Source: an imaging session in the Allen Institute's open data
# A motor cortex neuron keeps firing while its rewards fade away

A mouse earned water through the fluorescence of one neuron in its motor cortex. It succeeded on 17 trials in a row, then on only 4 of the next 25. That looks like an animal giving up, or a neuron falling silent. But the mouse still collected each of those four rewards within a third of a second, and the neuron produced 6.6 calcium transients a minute both before and after the collapse. The image was growing dim, and the fixed level that the cell had to exceed slid out of its reach.

The session thus became an unplanned experiment on what a patch of motor cortex does when easy rewards are gradually withdrawn. In the six minutes it had, the neuron that controlled the water did not measurably compensate. Three other cells, which already fired together before the task, did change: they began to burst in the first seconds after the cue that starts each trial. Their bursts probably accompany a movement, and the controlling neuron joined fewer than half of them.

## The circuit and the task

Layer 2/3 of motor cortex is a recurrent network in which sensory and long-range inputs meet activity related to the animal's own movements. A brain–computer interface lets the experimenter declare one of its cells the output, and ask whether the brain can find that cell. In published work with this task, mice raise the activity of this "conditioned neuron" within minutes, about 2.2-fold by the fortieth trial, and more than that of its neighbours (Functional reorganization of motor cortex connectivity during learning, bioRxiv 2026, PMC12991118).

Here 24 hand-picked cells were followed at 19 frames per second, 125 µm deep in the primary motor cortex of a head-fixed adult female. She carried the red calcium indicator jRGECO1a under the Thy1 promoter, so the cells are presumably pyramidal neurons, although an injection of unnamed material and a laser wavelength better suited to green indicators leave the source of the signal uncertain. Each trial began with the water spout withdrawn and a sound cue. Whenever the conditioned neuron's raw fluorescence exceeded a threshold, the spout stepped closer, faster for brighter signals. Nine steps of 0.7 mm within ten seconds made water available for a lick.

After about four minutes of spontaneous activity, a first target cell was tried for ten trials and earned three rewards. Control then passed to a second cell for 42 trials, lasting ten minutes. That cell is the conditioned neuron below, and the numbers come from its block unless stated otherwise. The spout's control signal followed it more closely than any other cell, with a delay of about 0.1 s. Activity is given as per cent above each cell's own slowly moving baseline, and changes as percentage points. How much earlier training the mouse had is not recorded.

## 1. The light failed, and the neuron carried on

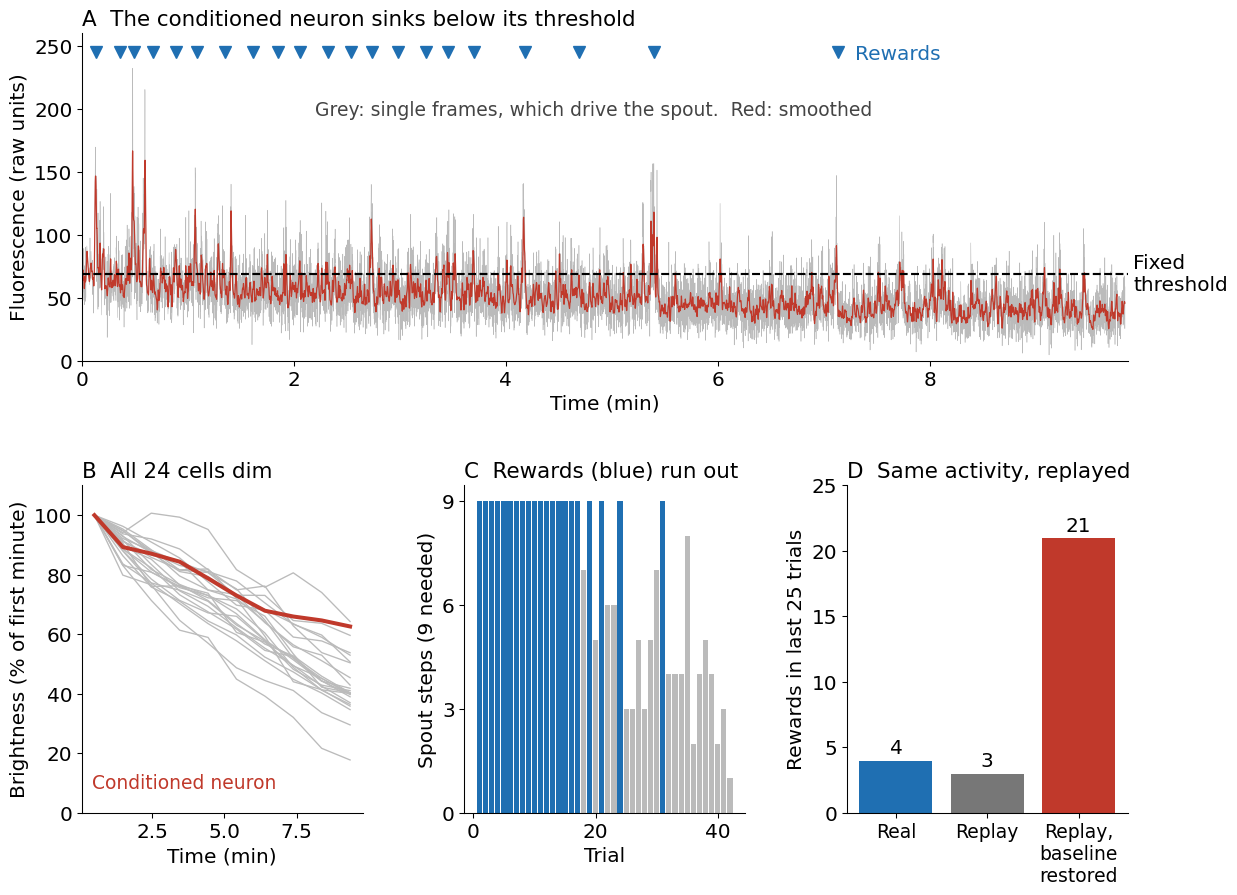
All 24 cells dimmed. Between the first and last minute the median cell lost 60% of its brightness, with a range of 36% to 82%. The conditioned neuron dimmed less than almost any other, but it sank from 64 to 40 raw units while its threshold stayed at 69. It spent 26% of its time above threshold during the first 17 trials, and 9% afterwards.

Its activity did not follow suit. It gave 25 transients in the 3.8 minutes before the first missed trial and 40 in the following 6.1 minutes, the same rate. Its mean level was 12% above baseline in the first period and 13% in the second. Transients are harder to see in a dim image, and steady firing would be absorbed into the baseline, so a modest increase could be hidden. At equal noise the two halves of the block hold about 24 and 32 transients, a difference within chance.

Replaying the recorded fluorescence through the task's rule reproduces the outcome of 41 of the 42 trials. With the baseline held at its first-minute level, the same activity earns 21 rewards in the last 25 trials instead of the real 4. Other ways of undoing the dimming give 12 to 25. Dimming is therefore enough to explain most of the collapse.

The cause was probably optical. Cells with almost no transients faded too, noise fell as expected when fewer photons arrive, and the decline was almost perfectly straight. It had begun before the task and continued across a six-minute pause in recording. The image drifted sideways by only about 2 µm. A slow loss of immersion water or of focus would fit, and bleaching cannot be excluded.

## 2. The early rewards asked little of the neuron

The perfect opening run is no evidence of skill. The cell's resting level then lay within about one noise width of the threshold, so chance flickers in single frames moved the spout. Only a quarter to a third of the steps in those 17 trials fell during a clear transient. With its clear transients replaced by noise, the neuron would still have won about 14 of the 17. Pure noise, with no neuron behind it, would have won about 5 to 11, depending on where the resting level is placed.

The spout mostly crept in, taking a median of 7.3 s, and trials did not get faster over the run. This differs from the published task, in which brief bursts deliver most of the movement in the last second before reward.

Whether the cell's timing counted for anything is unclear. Sliding its early activity to random times relative to the trials still yields 13 to 16 rewards on average, and all 17 in 3% to 17% of attempts, depending on how it is slid. Reward was at first only loosely tied to firing, and later it was hard to get at all. A plausible reason for the lack of learning is that neither phase told the circuit clearly which cell mattered.

## 3. Activity is sparse and brief, and partnerships predate the task

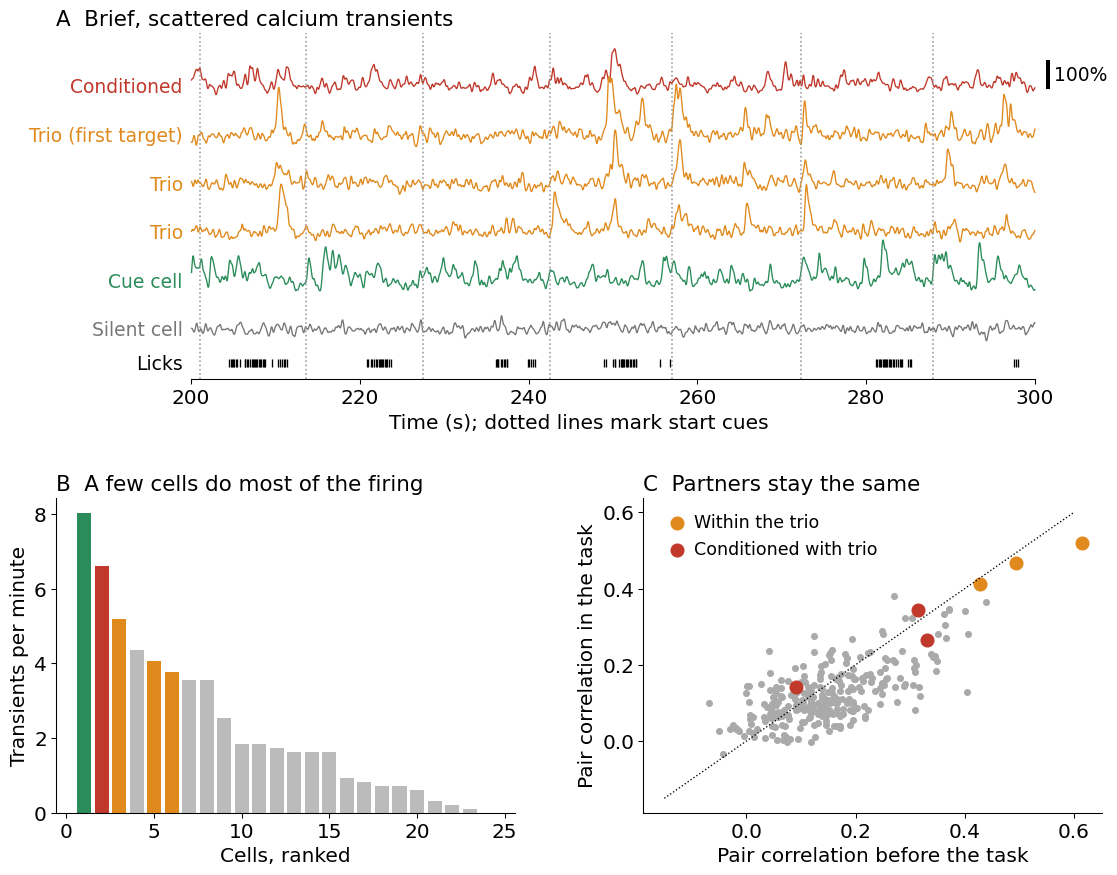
The 24 cells produced 554 clear transients, meaning peaks at least five times the noise. Only 7 downward deflections were as large. The median cell gave 1.7 transients a minute, the busiest gave 8, and the six busiest supplied 57% of the total. Four cells gave three or fewer in ten minutes; these near-silent cells serve below as a gauge of background signal.

A typical transient doubled the fluorescence and lasted just over half a second at half height. In the 15 most active cells the average transient fell to half its peak in about 0.3 s, with a range of 0.24 to 0.5 s. That is about twice the 0.11 to 0.18 s reported for jRGECO1a in the visual cortex of Thy1 mice (PLoS One 2018, PMC6181368), perhaps because firing here trails off gradually. Intervals between transients were about as irregular as those of a random process. The events are probably bursts of spikes, with single spikes lost in the noise. A signal this brief gives the spout only a short push for each burst.

Most pairs of cells were weakly coupled, with a mean correlation of 0.13 on a half-second scale. Three cells stood out, here called the trio. Their mutual correlation was 0.51 before the task, 0.50 in the first block and 0.47 in the second. One of them was the first target cell, so neither gaining nor losing control of the spout loosened its ties. The conditioned neuron was a looser associate of the trio, at 0.25 both before the task and during its own block.

Across all 276 pairs, coupling before the task predicted coupling during it with a correlation of 0.71, or 0.63 without the signal common to the whole field. The trio is unlikely to be one cell seen three times: its members had independent frame-to-frame noise, and each fired alone in roughly a quarter of its transients. Shared inputs or mutual connections could hold such a group together. Either way, the task worked on groupings that were already there.

## 4. The start of a trial reaches one cell reliably, and it is not the conditioned neuron

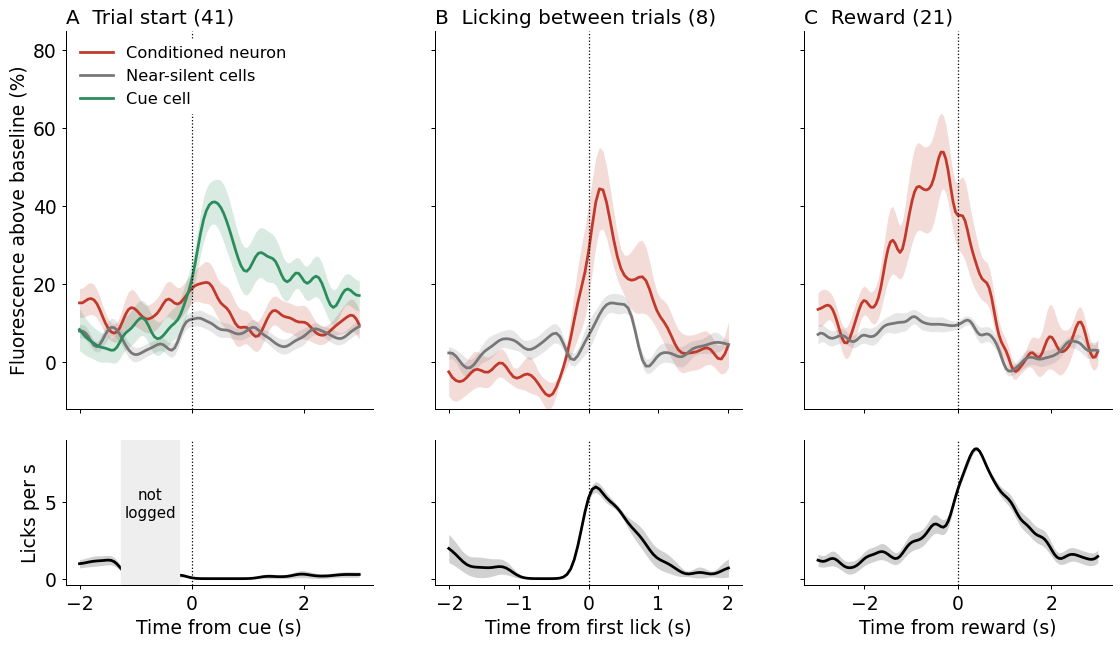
The curves show means and standard errors. In the second after the cue, 8 to 11 of the 24 cells, depending on the reference period, brightened more than expected from randomly timed cues. Much of this was a weak lift of the whole field, about 5 points even in the near-silent cells, which probably comes from surrounding axons and dendrites.

Only one cell clearly exceeded that shared signal. This "cue cell" rose by 25 points, peaked 0.3 to 0.5 s after the cue, and increased on 32 of 41 trials. It had also been the strongest responder in the first block. Its response showed no sign of history: 25 points after a rewarded trial and 25 after a miss, 22 before the collapse and 26 after it. It thus kept answering the start of a trial when trials had nearly stopped paying.

The cell was not specific to the cue. It also rose by 24 points when licking began, and by 13 after single steps of a spout still out of reach. The spout withdraws just before the cue, so the common trigger could be sound, touch or an orienting movement.

The conditioned neuron had no dependable response to the cue, averaging 3 points. It did show a 15-point rise in the early trials that later vanished, but a few large bursts and a lower level before the cue account for much of that. At no stage did it build up the response to the cue that would have made the task easy.

## 5. The conditioned neuron fires when licking starts between trials

Licking followed the spout's position. In the early trials the tongue touched the spout less than 0.5 times a second until the sixth step, and about 3 times a second from then on. Late in the block the same boundary held. Contacts became rare overall because 16 of the 21 failed trials never reached the sixth step. Licks at a distant spout would have gone undetected.

Twelve of the 24 cells brightened at the start of the 36 licking bouts, five of them beyond the shared signal. The conditioned neuron rose by 15 points. Within a trial this is ambiguous, since the cell itself brings the spout into reach. The cleaner cases are eight bouts between trials, when its activity moved nothing. It rose on all eight, by 33 points on average against 4 in the near-silent cells, and 22 points remained after allowing for brain motion and background.

This suggests a loop. Noise brings the spout near, the mouse begins to lick, and the input associated with licking excites the neuron and helps supply the last steps. Dimming would break the loop at its first link. The loop is a guess, and the evidence is mixed. Within trials, where it would act, the cell's rise was not distinguishable from the shared signal, nor was it over all bouts together. In the first block, before it controlled anything, it rose clearly on only four of eight bouts and fell on two.

## 6. After reward the conditioned neuron falls quiet while the tongue is still busy

In the second before reward the conditioned neuron stood 46% above baseline. That peak is largely built into the task: imaginary rewards, triggered by the same activity at shifted times, are preceded by 33%, with a chance range of 19% to 50%.

The depth of the fall that follows is not built in. One to two seconds later the cell was down to 2%, whereas after imaginary rewards it stayed at 14%, and none of 300 such replays fell as low. It dropped on 20 of 21 rewarded trials. A trial that simply timed out produced no such change. The protocol set aside about two seconds for blue light after every trial, and whether any was delivered is not recorded, but the fall was nearly complete before that period began.

Part of the lull is shared by the whole field. The other cells fell together from 16% to 6%, but the near-silent cells dipped by the same 10 points, so that fall could come entirely from background activity, blood flow or tissue movement. Allowing for motion and background shrinks the conditioned neuron's 12-point gap between real and imaginary rewards by about a third.

The neuron does not simply track the tongue. From 0.5 to 1.5 s after reward the mouse licked 5.6 times a second, faster than the 3.3 just before it, yet the cell sat at only 7%. It seems to belong to the start of an attempt to get water more than to drinking. One possible mechanism is a withdrawal of excitatory drive once the goal is reached, perhaps helped by local inhibition.

## 7. When rewards ran out, the trio moved its bursts to the start of the trial

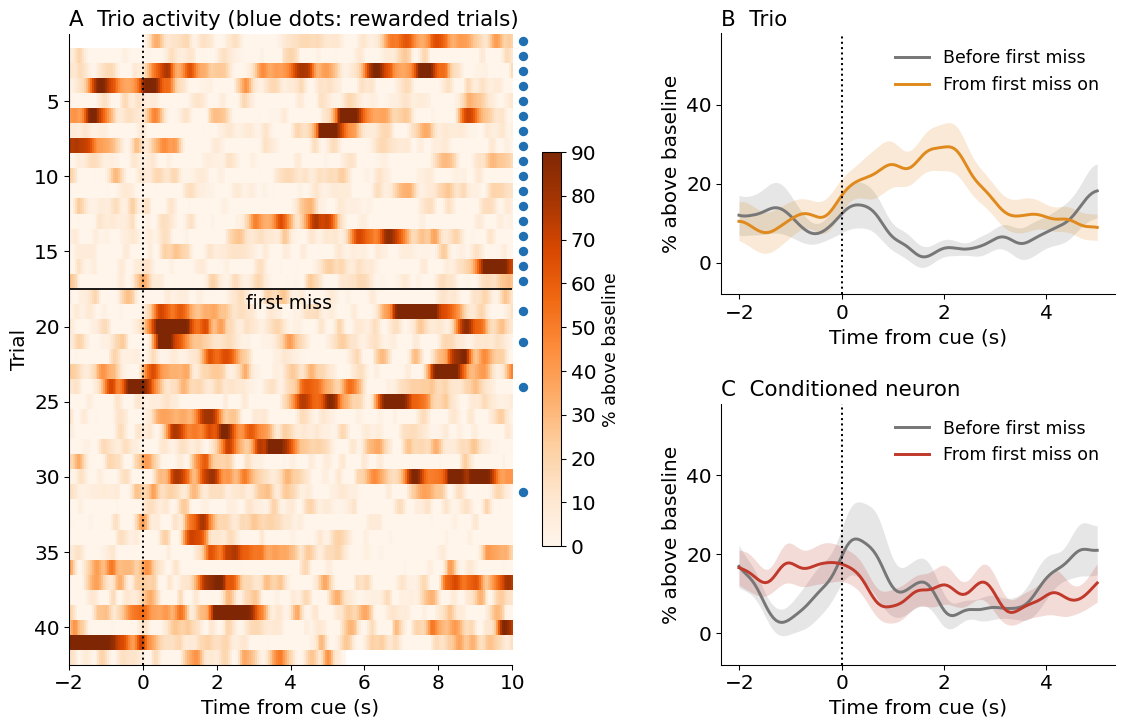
During the run of 17 successes, the trio began a burst within three seconds of the cue on just one trial, and on one more it was already active. On the trial after the first miss it burst half a second after the cue, and it did so again on the next two. Later bursts lagged the cue by about two seconds. In all, 12 of the last 25 trials opened with a trio burst, where randomly shifted timing gives about 5 (p = 0.01). The overall rate of bursts hardly changed, from 3.7 to 4.0 a minute. The group changed when it fired.

From one to three seconds after the cue, the trio's mean activity went from 4% to 25% above baseline, and each member showed the change separately. A fourth cell, loosely coupled to them, changed about as much. The near-silent cells went only from 5% to 8%. The conditioned neuron went from 8% to 11%, within chance. It fired within half a second of 5 of the 12 bursts, about as often as it joined the trio at other times. The change would not have rescued the first target cell either: replayed against its own threshold, that dimmed cell wins none of the last 25 trials.

The previous trial's outcome is a tempting explanation, since a burst followed the cue on 10 of 20 trials after a miss and 3 of 21 after a reward. But misses came late, so outcome and elapsed time are entangled. Two of the four late trials that followed a reward also opened with a burst. In the first block, six trials that followed misses showed no comparable rise. A lasting change of state may fit better than a memory of the last trial. The pattern was also noticed only after looking at the data, and it needs repeating.

The bursts probably accompany body movement. In 31 of 37 bursts with usable motion readings, the image matched its reference less well than usual, as happens when the brain shifts. The spout was still out of reach during all 12 late bursts after the cue, so licking at the air is among the candidates. Image motion alone is an unlikely source, because the events were large, upward and strongest in particular cells, and 13 of the trio's 22 points of change survived allowing for motion and background. Movement-related firing is known to be widespread in the mouse brain (Nature Neuroscience 2025, PMC12779545). My guess is that the mouse, no longer paid for waiting, began to answer the cue with a movement or a shift of posture that engaged a ready-made group of cells. No video exists to check this.

## What the session adds up to

In this one mouse, a small sample of layer 2/3 held a cell that steadily answered trial onset and spout movement, activity at the start of licking, a lull in the conditioned neuron after reward, and a tightly coupled group whose membership outlasted a change of target. When reward became scarce, the clearest change was in the timing of that existing group. The rewarded cell itself changed little.

One reading is that the first answer to failure is to try activity patterns the circuit already has, and that singling out one neuron needs a reliable link between its firing and reward. This session never supplied that link for long, so it says little about whether the neuron could have been trained.

